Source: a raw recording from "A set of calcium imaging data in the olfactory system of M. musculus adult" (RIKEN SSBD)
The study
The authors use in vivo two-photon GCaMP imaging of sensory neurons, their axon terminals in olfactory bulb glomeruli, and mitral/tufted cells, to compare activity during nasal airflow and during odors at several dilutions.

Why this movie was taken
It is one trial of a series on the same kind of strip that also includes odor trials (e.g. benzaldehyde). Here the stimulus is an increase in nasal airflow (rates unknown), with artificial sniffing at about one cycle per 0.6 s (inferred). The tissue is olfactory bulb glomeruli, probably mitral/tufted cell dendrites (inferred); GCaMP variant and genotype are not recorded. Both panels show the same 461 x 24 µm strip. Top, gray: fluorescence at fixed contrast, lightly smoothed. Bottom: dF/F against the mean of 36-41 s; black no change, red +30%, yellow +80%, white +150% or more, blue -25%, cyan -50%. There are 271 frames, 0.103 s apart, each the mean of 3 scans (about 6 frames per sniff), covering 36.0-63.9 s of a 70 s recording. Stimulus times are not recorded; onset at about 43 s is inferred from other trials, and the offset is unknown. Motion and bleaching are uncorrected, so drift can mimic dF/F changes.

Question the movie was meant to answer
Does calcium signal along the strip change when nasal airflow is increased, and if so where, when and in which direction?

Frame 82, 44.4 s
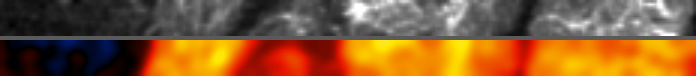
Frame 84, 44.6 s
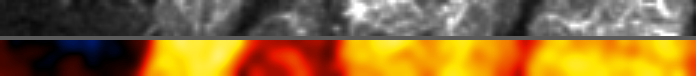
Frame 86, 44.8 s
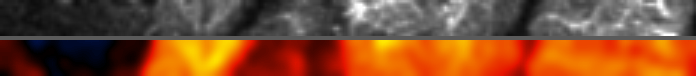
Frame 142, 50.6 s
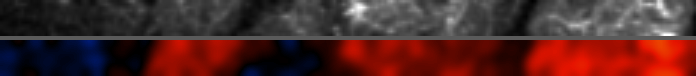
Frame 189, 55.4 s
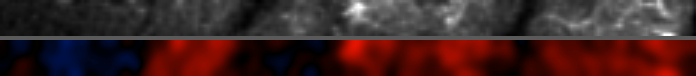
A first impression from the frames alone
Sustained calcium fades while the sniff-locked swing persists. Seen: cycle-averaged calcium falls by half by about 46-47 s and approaches the mean by 55 s. The far patch still swings by about 20 percentage points per sniff over 50-56 s, against about 14 at rest, until an abrupt collapse near 56.1 s. Inference: the stimulus probably continues while tonic drive is removed, so the glomeruli would go from signalling flow level to signalling each flow pulse. Receptor adaptation, presynaptic inhibition or slow inhibition in the bulb could do this. GCaMP nonlinearity could also make swings look relatively smaller when calcium is high, so early swings may be underestimated.

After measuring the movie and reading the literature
Flow response fades faster than its sniff pulses
When airflow through a mouse's nose was raised, calcium in three patches of the olfactory bulb jumped and then faded over seconds; the ripple at each sniff also shrank, but proportionally less, and this recording cannot tell whether sustained and pulsed drive really adapt differently or the sensor merely flattened the early pulses.

Missing tests come first: there is no flow record, no indicator calibration and no sensory-terminal recording of this strip. What follows describes one strip in two trials, six patch-trials in all.

Raising airflow produces an abrupt calcium rise near 43.8 s in three patches, fading with time constants of 1.5-2.7 s. In the far patch the mean falls from 58 to 11% and the swing at each sniff from 28 to 16 points, against 14 at rest and 7 afterwards. Late swing exceeds the rest mean in 23 of 24 late windows. So pulses stay larger than at rest until about 56 s, but they do not simply persist: swing declines in 6 of 6.

The swing does keep a larger share of its early excess than the mean in 6 of 6. An injected constant swing is recovered correctly, so fitting did not create this. Averaging three scans and smoothing scales swings about equally early and late (inference). The dF/F display can: offset was not subtracted, sensor saturation flattens early pulses, and colour clips in one of six. Motion is unlikely to explain it because the dim end lacks the rhythm.

Two explanations remain. One adapting gain followed by compression would make early swings look too small. Correction with a ceiling of 4x shrinks the gap in 6 of 6, to 0.03-0.09, and a single-gain simulation goes the same way. Swing rises with mean across rest, stimulus and post windows, clearest in the far patch. Against it, the gap never reaches zero in those corrections, late swing is above prediction in 5 of 6, and in the far patch swing and mean are unrelated in both trials once time is removed. The curve predicts across trials in only 1 of 3 patches. Sustained drive adapting more than pulse drive is therefore a live alternative, though removal of tonic drive with pulses spared is not supported.

In the airflow trial the phase shift is kept from early to late, suggesting that the stimulus continued; a sagging flow cannot be excluded. The odor trial behaves alike, so nothing here is special to airflow.

Tonic and sniff-locked glomerular components, both flow dependent, are known in rat, and adaptation to odors has been placed in sensory neurons or the bulb. What is left is their relative fading during one airflow step. Cause and site are untested, and the likely source paper was not available.

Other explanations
1. Sustained drive adapts more than pulse drive (about 30%), a graded form of the first reader's idea. For: gap in 6 of 6, surviving correction; positive late residuals in 5 of 6; no swing-mean link after removing time in the far patch. Against: swing also declines in 6 of 6; the residuals are 0.3-2.7 points outside the airflow middle patch (-0.03) and exceed the fit sd only in the two far patch-trials; stronger ceilings would shrink the gap further. The full version, tonic drive removed with pulses untouched, is not supported.
2. Flow itself sagged or had an onset transient (about 10%, can combine). For: no flow record, and a delivery transient could be shared by both trials. Against: constant sniff rate and kept phase shift in the airflow trial.
3. Motion, focus, bleaching or display (about 5%). Against: sub-pixel shifts, dim-end control, abrupt on and off, injection test. Left open: baseline drift of the mean; colour clipping in one patch-trial.
Indicator summation without adaptation would plateau rather than fade (inference). Site of adaptation cannot be told.

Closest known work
Nearest: PMC3398873 (Courtiol 2012, passages opened): rat bulb dye imaging with simulated sniffing; glomerular odor responses have a tonic component with a superimposed sniff-locked phasic one, both affected by flow rate and frequency. Same: the two components and flow dependence. Different: odor, dye, rat. Left as new: how the two fade against each other within one maintained airflow step in mouse glomeruli; I saw no such comparison in the passages.
PMC3027679 (passages opened): nasal flow alone changes rat bulb activity; electrophysiology.
PMC7378796 (passages opened): sniff-locked calcium in sensory inputs and mitral/tufted cells; no flow-step adaptation in the passages.
PMC8474650 (passages opened): bulb output declines more than nerve input over repeated odors; not within-step.
PMC4585128 (passages opened): odor habituation attributed to sensory neurons; tested before and after.
PMC3610170 (passages opened): sniff-based model of mitral/tufted signals with a habituation term; odor.
PMC6666155 (Oka 2009): not openable.

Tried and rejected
My first report leaned on a swing-mean correlation from overlapping windows; with non-overlapping windows and time removed it is much weaker, so I lowered that explanation. A stronger correction subtracting the display floor nearly closed the far-patch gap (0.28 v 0.25), but the floor may not be the detector offset, so I do not rely on it. Swing time constants were too uncertain to compare. The simulation exaggerates swings and was not fitted. Benzaldehyde phase shifts vary widely (far +15/+6, middle +69/+66, first -48/-63 degrees) and are not used. In that trial the first patch rebounds after offset, and its post-stimulus windows are not a resting floor. Ten searches were used; an eleventh was refused.

